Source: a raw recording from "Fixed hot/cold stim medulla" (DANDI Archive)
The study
Live larval zebrafish were imaged by two-photon microscopy while the water flowing past them was warmed and cooled, to ask how medulla neurons represent hot and cold. Hindbrain planes were recorded one after another, each during its own run of the same temperature sequence.

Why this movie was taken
It is one recording of that collection, not chosen for its content, and may be uneventful. Fish 95, 6 days post fertilisation, nac -/-; Elavl3-H2B:GCaMP6s; plane index 14, aimed at the medulla, possibly including neighbouring regions. The indicator sits in neuronal nuclei, which brighten when active. One grey panel, 171 frames, 0-1068 s, each a 6.3 s average of 15 raw frames; 0.893 µm per pixel. Approximate temperatures: 24.6 °C at first; cooling 33-80 s to 19.2; warming 80-107 s to 24.7 and 138-164 s to 30.2; cooling to 28.5 by 196 s; warming to 33.2 by 216 s; cooling 319-420 s to 19.0; warming 502-548 s to 24.7 and 631-661 s to 31.7; cooling 726-808 s to 25.8 and 873-929 s to 18.7; warming 972-1008 s to 28.1; cooling 1022-1052 s to 25.3; warming to 28.6 at the end. Smoothed, fixed contrast; no motion or bleaching correction. Speckle is photon noise; focus can drift; orientation may be rotated or mirrored.

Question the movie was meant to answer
Does nuclear fluorescence change with water temperature, and if so where and when?

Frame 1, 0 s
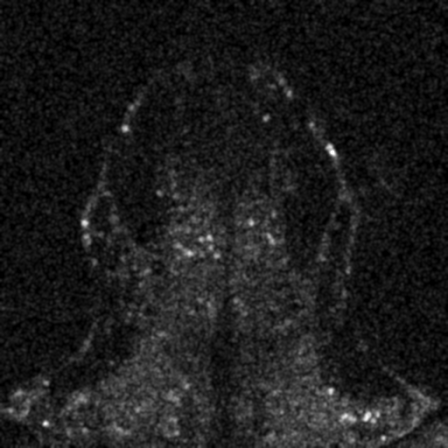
The medulla of this six-day-old larva receives temperature information from the skin and helps turn it into swimming and turning. In larval zebrafish, other work shows that trigeminal sensory neurons report heating to the hindbrain, where some cells follow temperature itself and others its rate of change. Cold is less well understood. The coming coolings and warmings ask which neurons respond to each, and whether any respond to both.

H2B holds GCaMP6s in neuronal nuclei, so the signal follows calcium that reaches the nucleus after spiking. It rises and decays over seconds, and single spikes are lost in these averages. GCaMP brightness also depends on temperature, so a uniform change would be weaker evidence for activity than a change confined to certain nuclei.

At the 24.6 °C baseline, most neurons are dim and only scattered nuclei stand out: paired clusters beside the midline midway along the tissue, and a lateral group at the broad end. A darker midline, probably a cell-poor seam or ventricle, separates the two halves. The tapering end is probably caudal, though orientation is unconfirmed. The thin bright outline is probably skin, whose spots may be autofluorescent. One frame cannot separate active nuclei from those with more indicator, so this is only the reference state.

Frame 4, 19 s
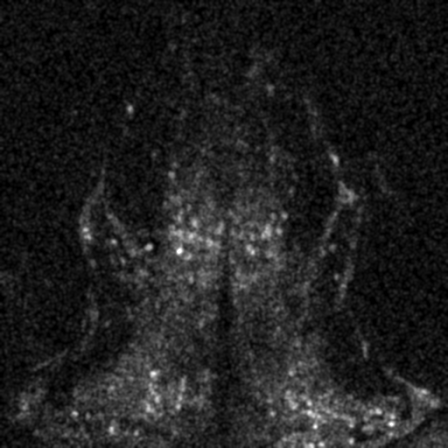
The brain is probably shifting through the focal plane, so different neurons are being sampled before any temperature change. The water is still near 24.6 °C, so nothing here can be a response to cooling. Over 19 s the skin outline progressively loses stretches and bright spots and gains others. The dark midline seam also narrows and becomes sharper between the paired clusters. Spiking would not reshape skin or a midline gap, but a moving plane would.

The paired clusters remain on both sides of the midline and look fuller, although individual bright nuclei are replaced by others. At the broad end, more nuclei stand out on both sides, some in short rows, so the group is less one-sided than it first appeared. Spontaneous firing, or a response to the scanning laser coming on, could add to this brightening, but the frames cannot separate these from drift. The first frame is therefore a poor reference for individual cells; the approach to 33 s will be a better one if the tissue settles.

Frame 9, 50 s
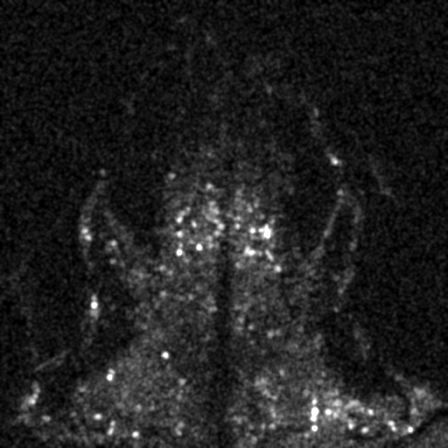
A subset of medulla neurons is probably responding to the cooling, which began at 33 s and has brought the water to roughly 22.6 °C. At 38 s the paired midline clusters look much as they did just before cooling. By 44 s many of their nuclei brighten on both sides, and at 50 s they are brighter still. Scattered nuclei also appear along the medulla and at the broad end, including a few isolated bright ones.

The rise is strongest in selected cells: the brightest cluster nuclei gain about twice as much signal as the brightest spots in the medulla between clusters and broad end. It is not confined to them, though. That intervening tissue also brightens by roughly a quarter, so weak widespread activity, or cold acting on GCaMP itself, may add a shared part.

Several cluster nuclei keep their places from 25 s onward and the skin pattern is unusually steady, so drift has eased. It is not excluded: nuclei look sharper, and the skin brightens too.

One lateral group at the broad end was already bright at 25 s, before cooling, so spontaneous firing or drift must explain its onset. Rewarming from 80 s will test whether the others follow temperature.

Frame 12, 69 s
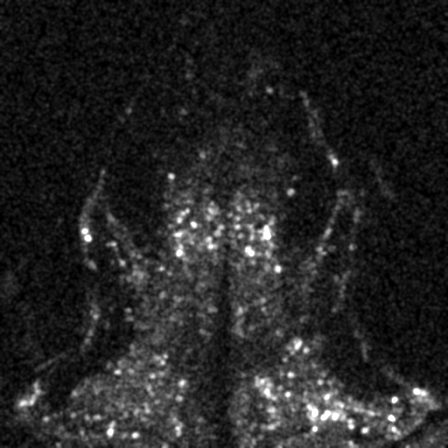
More neurons at the broad end are becoming active as the water cools towards 20.5 °C, while the midline clusters go on brightening, by about a further fifth between 50 and 69 s. On the stronger side, one broad-end group near the midline and another farther out brighten progressively from 57 to 69 s, and by 69 s more nuclei join them on both sides. The medulla in between stays dimmer but is not flat: by 69 s it is roughly half as bright again as before cooling. Part of the rise is therefore shared, through weak widespread activity, the indicator's own response to cold or a change of depth, and the separate bright nuclei are the better evidence for selective recruitment.

Because cooling runs at a roughly steady rate, the later recruitment could mean these cells need colder water or integrate the input. A slowly building nuclear signal would look similar.

Not every neuron seen at 50 s persists. A bright isolated nucleus and a nearby pair at the broad end fade by 57 s, and one cluster nucleus is lost by 63 s, so these were brief firing or cells leaving focus. Spots along the skin change too, and many broad-end nuclei sharpen together at 69 s, so drift probably contributes there. The cluster nuclei that keep their places are the safer evidence.

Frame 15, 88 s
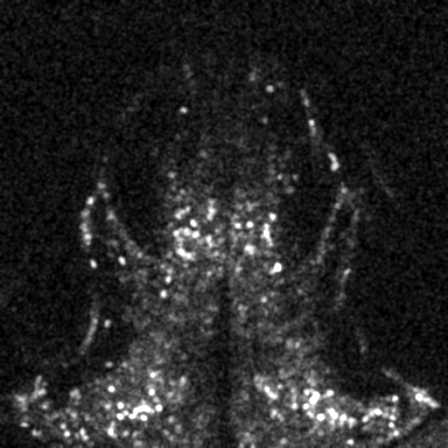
Broad-end neurons on the formerly weaker side are probably joining the response around the coldest point, making the activity more bilateral. At 75 s that side holds only scattered bright nuclei. A compact group lights up by 82 s and strengthens by 88 s, while groups on the opposite side stay bright. Because cooling reversed at 80 s, these cells could be responding to the lowest temperature, to the start of warming, or late to accumulated cold. Drift is a real rival: spots along the skin change over the same frames, and fine-grained tissue there gives way to sharp nuclei.

The midline clusters keep many of their bright nuclei at 88 s, when the water is only about 21 °C. With so little rewarming and slow nuclear calcium clearance, their persistence does not yet test temperature-following. One small broad-end group nearer the clusters fades between 82 and 88 s, possibly an early drop in cold-driven firing. Meanwhile two lateral nuclei just beyond the clusters appear at 82 s and persist, so the changes run in both directions.

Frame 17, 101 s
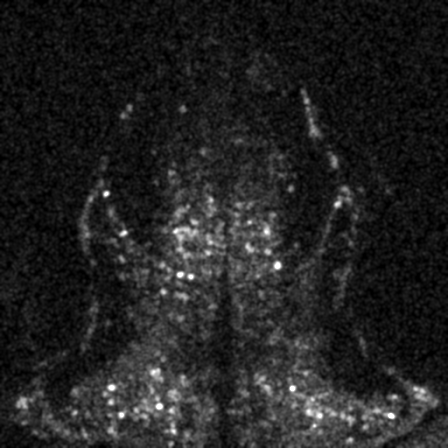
Medulla neurons stay active for at least 14 s into the warming before many of them lose nuclear calcium, probably because their cold drive outlasts the reversal. At 94 s (about 22 °C) both midline clusters are brighter than at any earlier time, with a few more nuclei at their broad-end edge. By 101 s (about 23.5 °C) most cluster nuclei dim on both sides, and the broad-end groups thin out too. Nuclear GCaMP6s decays with a time constant of about 3.5-4.1 s in larvae (PMC8154985), so the lag is too long for clearance alone. The cells probably kept firing while the water was still cool, as cells that follow temperature itself would, although a brief drive from the onset of warming could explain the peak at 94 s.

The response is not uniform. Two neighbouring nuclei on one side, just beyond the clusters, rise from 94 to 101 s, making them candidate warming-responsive cells, while an isolated nucleus on the other side stays bright. These sharp nuclei argue against general blurring or a pure temperature effect on GCaMP. Skin spots fade and shift gradually over the same frames, so a change of plane probably contributes to the dimming.

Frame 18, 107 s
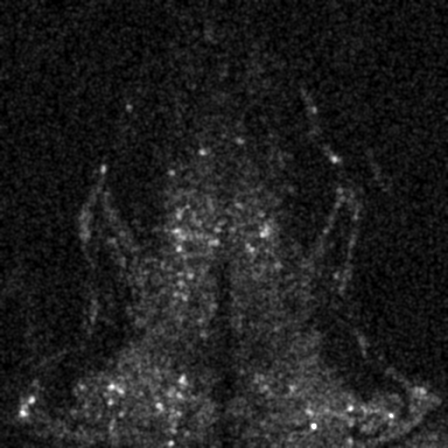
Medulla neurons have probably lost most of their cold-driven activity as the water reaches 24.7 °C, back at its starting temperature. The midline clusters dim further on both sides, to about their brightness before cooling, leaving a few bright nuclei in each, and several broad-end nuclei fade as well. Together with the decline already seen at 101 s, this fits cells that follow temperature.

The two neighbouring nuclei and the isolated opposite one collapse within a single 6 s frame. That weakens my earlier suggestion that the pair responds to warming, because the water was still warming. Nuclear GCaMP6s can clear most of its signal in that time (time constant 3.5-4.1 s, PMC8154985), so the speed alone does not rule out a stop in firing. However, skin spots vanish and appear over the same interval, the largest change since the opening frames, so a shift of plane probably took some cells out of focus.

Other nuclei brighten instead: two toward the tapering end and a few at the broad end. They could be warming-responsive or newly in focus; the pause before 138 s will help separate these.

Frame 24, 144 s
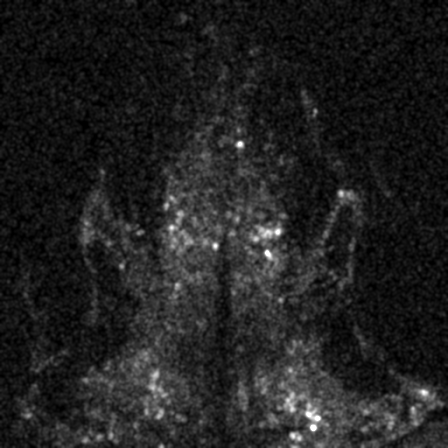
Some medulla neurons gain nuclear calcium while the water holds near 24.7 °C, so part of this activity cannot be a response to ongoing temperature change. From 113 to 119 s the midline clusters keep thinning, consistent with cold-driven calcium clearing. A nucleus beside the midline then stands out by 119 s and persists. Of the two candidates toward the tapering end, one is lost by 113 s, while the other strengthens through the pause, arguing against a brief response to warming rate. Delayed firing after rewarming, spontaneous firing or drift remain possible.

One midline cluster starts recovering at 126-138 s, before warming could drive it. At 144 s, near 26 °C, it is fuller, and broad-end groups brighten on both sides, most strongly on that cluster's side. These could be early warming responses. However, a skin spot disappears and tissue toward the tapering end comes into view in the same frame, so a plane shift probably contributes. Continued warming to 164 s will test them.

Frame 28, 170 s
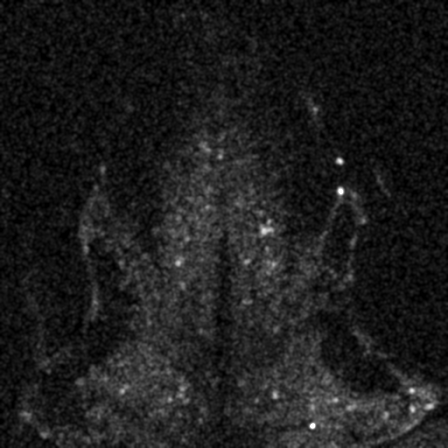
Warming probably excites broad-end neurons early in the ramp, but brain movement then obscures whether they keep firing. By 151 s, near 27.4 °C, the groups on both sides gain nuclei, including a lengthening row on one side, and paired patches light up beside the midline seam. This continues the rise seen at 144 s and fits a bilateral warming response, although a bout of attempted swimming would also engage both sides.

At 157 s most of these nuclei vanish although the water is still warming. Some cluster nuclei and a few paired lateral groups stand out at 163 s, then most fade again by 170 s, just after warming ends. Nuclear GCaMP6s can lose most of its signal in 6 s once firing stops (time constant 3.5-4.1 s, PMC8154985), so brief bursts are possible. But the skin pattern changes more between 151 and 157 s than at any earlier step, and a skin spot appears at 157 s, nearly disappears at 163 s and returns at 170 s. The tissue is probably shifting between depths, perhaps because the warmed fish moves.

One broad-end nucleus and part of one midline cluster persist throughout, making them safer to follow. The tapering-end candidate fades by 151 s during warming, so it does not simply follow heat.

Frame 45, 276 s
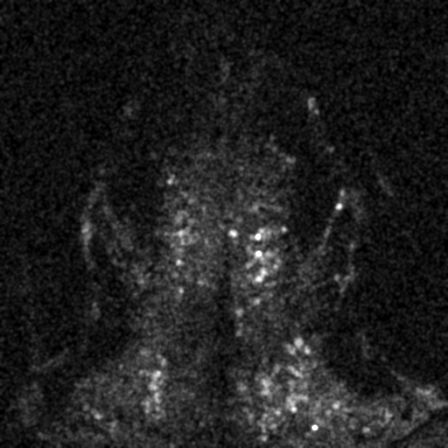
Medulla neurons respond first to a small cooling in warm water, and later become most active as the hot water slowly eases from 33.2 to about 32.4 °C, so this late rise cannot be a response to ongoing warming. One broad-end side is dim at 176 s, but during the cooling a group of its nuclei lights up by 182 s (about 29 °C) and is still bright at 188 s, with two nuclei in the midline cluster on that side. They fade from 195 s, as warming begins, and are lost by 207 s; the skin pattern is fairly steady while they appear, so cooling probably drives them. On the opposite side, a compact broad-end group appears at 207 s during warming and weakens by 226 s, making it a candidate warming-responsive group.

Near 33 °C, broad-end groups gain nuclei on both sides from 239 to 258 s while the midline clusters stay mostly dim. From 264 to 276 s one cluster lights up strongly, its partner only modestly, and the compact group returns. Sustained heat, the slow cooling, spontaneous firing or swim-related activity could drive this. Skin and seam outlines also change gradually, so drift probably adds to it.

The clusters' brightening in both cold and heat weakens my earlier reading that they simply follow cold.

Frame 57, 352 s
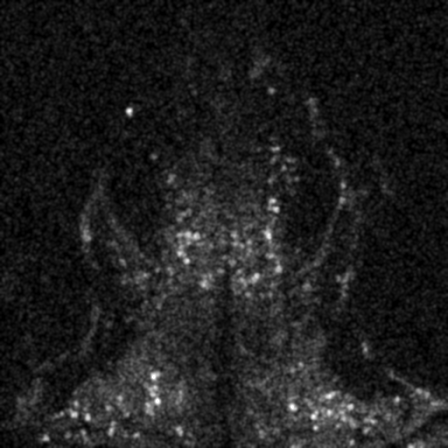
Midline-cluster neurons may respond to falling temperature, rather than only to cold, because their nuclei brighten while the water is still warm. The stronger cluster's burst at 276 s fades by 289 s, as its partner gains a few nuclei. Both are subdued and diffuse by 302-314 s, although the water is still near 32 °C. After the cooling ramp starts at 319 s, nuclei re-emerge on both sides at 327 s and become more distinct by 352 s, when the water is about 27.6 °C. The gain is in separate nuclei, mainly in one cluster; overall cluster brightness hardly rises, so this is weaker than the first cooling response.

A row along one lateral edge of the medulla, toward the tapering end, also builds from 327 to 352 s, as do far-lateral broad-end nuclei on both sides, although some of those were bright by 314 s.

The compact broad-end group weakens by 314 s, before the ramp, so it does not simply follow heat; adaptation or drift could explain this. The opposite group near the midline stays bright throughout, so it tracks neither. The skin outline changes steadily with the cooling and a skin spot sharpens markedly by 352 s, so the new nuclei could partly be a different depth coming into focus.

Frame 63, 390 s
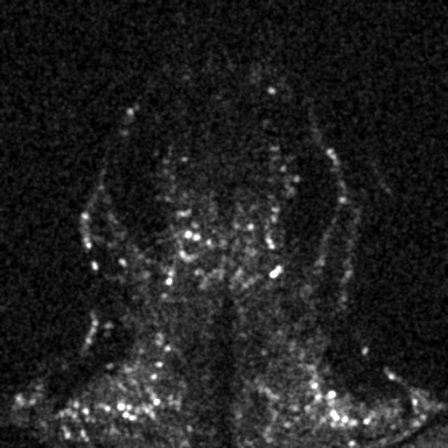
Continued cooling probably recruits more medulla neurons before the water has fallen past the original 24.6 °C, which further supports a response to falling temperature rather than absolute cold. Two adjacent nuclei in one midline cluster strengthen from 358 to 371 s (about 27 to 25 °C), then stay bright to 383 s. A lateral pair near the opposite cluster builds over the same frames and persists to 390 s, as do nuclei appearing at the first cluster's broad-end edge by 371 s.

Broad-end neurons join later on both sides, mainly from 377 to 390 s, near 24.5-23 °C. In the first cooling they joined below about 22 °C, so a single cold threshold does not explain them; accumulated cooling or a slow build-up of nuclear calcium could.

The response is selective: nuclei closest to the seam fade by 390 s. However, the skin outline sharpens and gains spots from 371 s, and a lateral row emerges opposite the earlier one, so tilt or drift probably explains some arrivals and losses, especially at 390 s.

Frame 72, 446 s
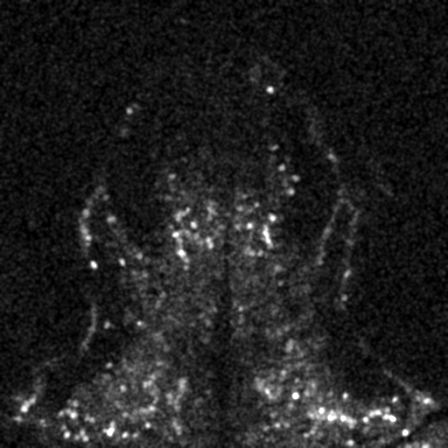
Midline-cluster neurons probably stay active in steady cold, so the falling-temperature reading in my last two notes is incomplete. Cooling ends near 19 °C at 420 s, yet several nuclei on both sides, including the elongated bright group at the lateral edge of one cluster, remain bright at 446 s, 26 s later. Nuclear GCaMP6s decays with a time constant of about 3.5-4.1 s in larvae (PMC8154985), so clearance would have to be far slower in the cold to explain this. They may combine a response to cooling with one to cold itself; the hold to 502 s will test this.

Other neurons do not persist. Broad-end nuclei are plentiful on both sides from 402 to 427 s, then thin by 440-446 s, mainly nearer the midline, while an outer row on one side stays bright. These could be adapting or cooling-rate cells. But the skin outline, steady from 402 to 433 s, starts to shift back as they thin, although the temperature is constant, so loss of focus is a real rival. The lateral pair dims at 402-408 s, returns at 415 s and is lost by 440 s, so it follows neither temperature nor cooling smoothly. The seam extends between the clusters after 390 s and skin spots change.

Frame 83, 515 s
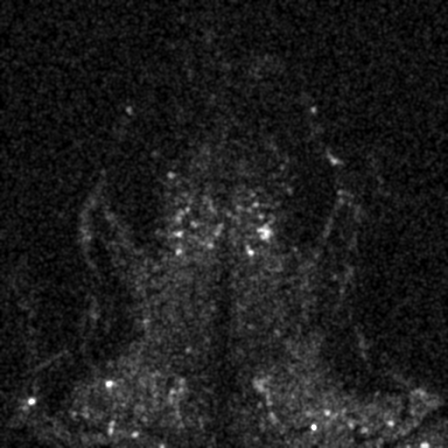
A core of midline-cluster neurons is probably driven by cold itself, because their nuclear calcium stays high long after cooling ended. Through the hold near 19 °C, several nuclei on both sides remain bright to 503 s, 83 s after the ramp stopped, even though the skin outline shifts steadily over that time. The elongated lateral group becomes a compact bright focus by 490 s, and a pair at its cluster's broad-end edge persists from 459 s. Slow GCaMP6s clearance alone cannot explain activity that is held or growing for so long.

Other neurons fade in steady cold, as adapting or cooling-rate cells would. The lateral row toward the tapering end goes stepwise from 446 to 490 s, while the outer broad-end row thins unevenly, rebounding at 477 s. Because the section is moving back through the tissue over the same frames, some of them have probably just left focus.

At 515 s, 13 s into warming and near 20.6 °C, cluster nuclei have lost about a third of their signal and many broad-end nuclei dim, though the compact focus and its neighbour remain. The skin pattern changes only modestly from the end of the hold, so early loss of cold drive is more likely than a focus shift alone.

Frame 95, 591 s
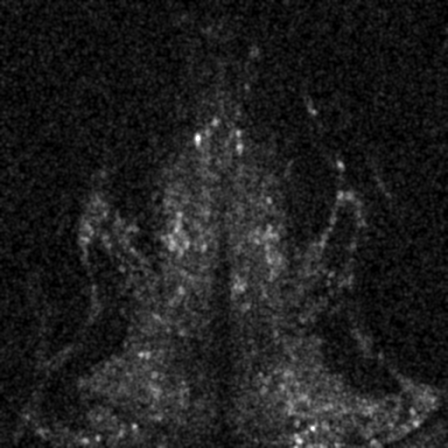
Cold-driven neurons in the midline clusters are probably switching off as the water warms, which supports their being driven by cold itself. Nuclei on both sides fade from 515 to 540 s (about 23.7 °C), and the compact focus dims stepwise until little remains at 553 s. Nuclear GCaMP6s clears in seconds (time constant 3.5-4.1 s, PMC8154985), so a decline spread over nearly 40 s fits firing that falls with the cold, rather than clearance after an abrupt stop. Broad-end groups beside the midline instead brighten or persist at 528 s, then mostly vanish by 540 s while warming continues, so they are at best brief warming responders.

During the hold near 24.9 °C, nuclei at the tapering end appear by 553 s and become bilateral by 591 s. One cluster regains nuclei at 578 s, and both sides show broader patches at 591 s, partly nearer the broad end than the earlier clusters. No temperature change drives this; delayed or spontaneous firing is possible. However, the skin pattern changes strongly at every step from 521 to 553 s, and tapering-end tissue comes into view from 540 s, as partly happened near 144 s. Drift that follows the warming itself probably contributes both to the losses and to these new nuclei.

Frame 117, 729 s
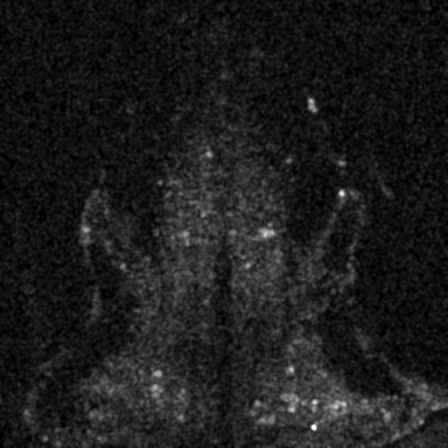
Medulla neurons fire in a brief bilateral burst at 597 s, although the water has been near 24.9 °C for almost 50 s. Both clusters, paired patches beside the seam, a row on one side and a large broad-end group on the other brighten together, then nearly all are gone by 603 s. The skin pattern holds through it, and nuclear GCaMP6s can clear that fast (time constant 3.5-4.1 s, PMC8154985), so real firing is likelier than drift. The layout resembles that at 151 s, which weakens my warming interpretation; an attempted swim or spontaneous event could cause both.

A cluster pair is already bright at 628 s, before warming starts at 631 s. During the warming it spreads into a group running through that cluster, strongest at 647 s (about 28.5 °C), while the opposite cluster hardly changes. This may be a warming response. Its loss at 653 s coincides with one of the largest changes in the skin pattern, so it may have left focus.

Near 31.7 °C, a group on that side builds again from 685 s. Both clusters, and broad-end nuclei mainly on that side, brighten to a peak at 710-716 s and fade by 722-729 s. The temperature and skin pattern are fairly steady over the rise, so a late response to sustained heat, or swim-related firing, explains it better than drift.

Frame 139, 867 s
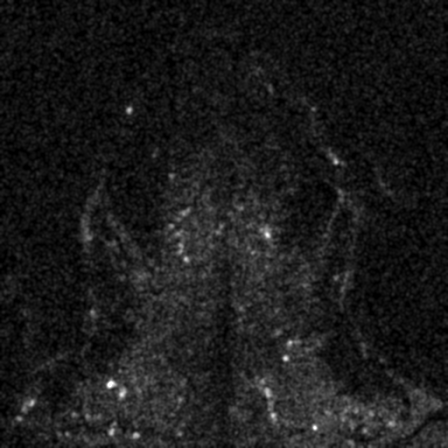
Midline-cluster neurons again become active as the temperature falls through warm water, so cold itself is probably not required. As the water cools from 31.7 °C, nuclei on both sides increase from 754 to 773 s and are bright from 773 to 798 s, about 29 to 27 °C. Most then dim by 842 s, while the water drifts only slowly from 25.8 to about 25 °C. This rise during the ramp and decay after it fits cells signalling cooling rate, or adapting to the step, alongside the cold-sustained core seen earlier. A focus at one cluster's lateral edge fluctuates but is bright again at 867 s, so its activity does not require cold either.

A broad-end group near the midline strengthens by 754-773 s but is lost by 823 s. New bright nuclei there at 867 s precede the next fast cooling, so spontaneous firing or drift must explain them.

The skin pattern shifts steadily through the ramp, with spots switching between 773 and 798 s, so a plane shift probably inflates that peak. The opposite skin spot then persists to 867 s and the pattern is steadier from 798 to 842 s, making the later decline more credible, though not free of drift.

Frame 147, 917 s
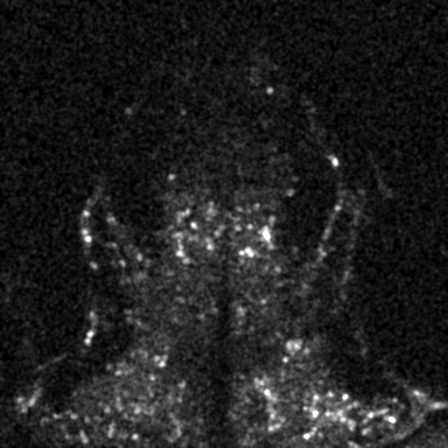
Cooling is again recruiting neurons on both sides of the medulla, and this response builds more steadily than the earlier ones. The midline clusters are already fuller at 873 s, as the fast ramp starts near 24.2 °C, so that first step cannot be driven by deep cold. They then gain nuclei from 898 s (about 21.7 °C) and are brightest at 917 s (about 20 °C). Many nuclei keep their places, including the focus at one cluster's lateral edge. This graded rise fits calcium accumulating in neurons driven by cooling, cold or both.

Broad-end neurons join in stages: a few intense nuclei on one side by 892 s (about 22.3 °C), then groups on both sides from 898 to 917 s. They join after a smaller total drop than in the second cooling, so accumulated cooling explains them less well than I suggested at 390 s; a range of cool thresholds, probably about 25-20 °C, fits better.

Two bright broad-end nuclei instead fade by 886 s. Skin spots brighten and sharpen from 898 s, so a focus shift probably exaggerates the late rise, especially at 917 s.

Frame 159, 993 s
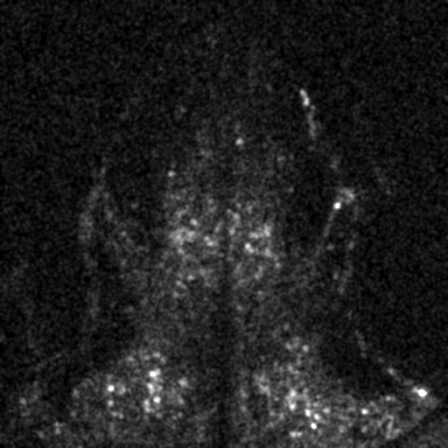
A core of midline-cluster neurons again stays active in steady cold, supporting a drive from cold itself. Cooling ends near 18.7 °C at 929 s, yet many nuclei on both sides, including the focus at one cluster's lateral edge, keep their places and remain bright at 967 s, 38 s later. At the broad end, a row on one side also persists, whereas the group nearer the clusters on the opposite side fades by 955 s, as adapting or cooling-rate cells would. A nucleus just beyond one cluster peaks at 942 s and then dims, so it does not follow the steady cold.

At 980 s, 8 s into warming, the clusters are only slightly dimmer. By 993 s (about 24 °C) they are diffuse, and new broad-end nuclei shine on both sides. Warming-responsive cells are possible, but the skin outline is replaced and tapering-end tissue appears in the same step, so a plane shift probably dominates. Similar shifts during earlier warmings suggest heating may move the fish or its mount, making apparent warming responses the least secure.

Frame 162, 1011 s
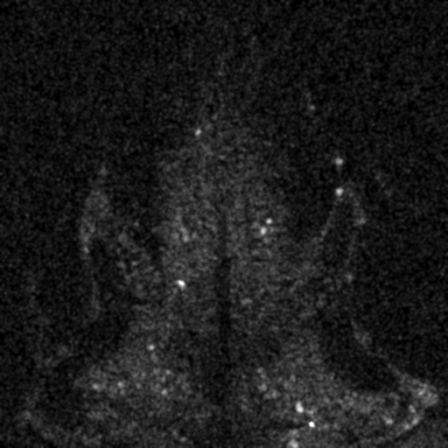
Medulla neurons brighten briefly during this warming, but a change of plane seems to end the view of them. From 993 to 999 s (about 26 °C) both midline clusters brighten again, a row beside the midline on one side of the broad end intensifies and so does a larger group on the other. By 1005 s (about 27 °C) the broad-end groups remain bright as separate nuclei, while the midline clusters dim except at their edge nearest the broad end. A chain of nuclei also emerges between one cluster and the broad-end row. Cells driven by warming could explain this, and a similar layout appeared during warming at 151 s. But much the same layout also flashed up at 597 s in steady water, so an attempted swim or arousal that warming merely makes likelier is an equally good reading.

At 1011 s, 3 s after warming ends, nearly all these nuclei vanish, leaving a few isolated ones. Nuclear GCaMP6s can clear much of its signal in 6 s (time constant 3.5-4.1 s, PMC8154985), but here the seam sharpens and skin spots are replaced in the largest single change of the recording so far, so loss of focus probably dominates. Skin already changes by 1005 s, so drift may also have revealed the chain.

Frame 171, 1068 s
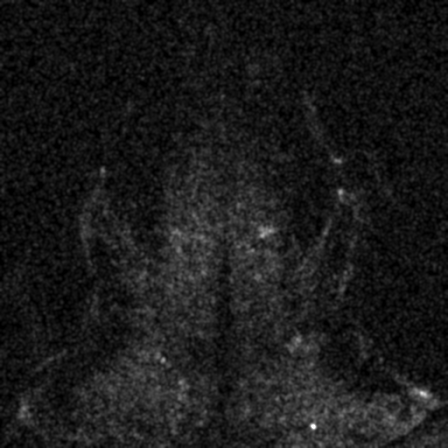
Broad-end neurons on one side probably respond to this small cooling in warm water, whereas the midline clusters do not clearly respond. Their group is faint at 1018 s, gains nuclei by 1030 s (about 27.4 °C), and has two intense ones at 1043 s (about 26 °C). It weakens through 1049-1055 s, as cooling ends, and the outer part of the other side brightens briefly too. At least two of these nuclei lie where nuclei lit up at 182-188 s, during the earlier small cooling from 30 °C, so the response has now repeated. Two skin spots hold their places meanwhile, so drift is a weaker explanation, although delayed firing after the previous warming is possible. Thresholds of 25-20 °C, proposed at 917 s, cannot describe these cells.

The midline clusters stay close to their 1018 s level through 1055 s. At a cooling rate similar to that of the 726-808 s ramp, this suggests that the size of the drop, or the temperature reached, matters as well as rate.

One broad-end nucleus stays bright throughout, so it is not tracking temperature. By 1068 s, during rewarming, the active group is lost as the skin outline changes and a new lateral patch appears. A plane shift again obscures the warming response, leaving cooling and cold responses the better-supported finding.

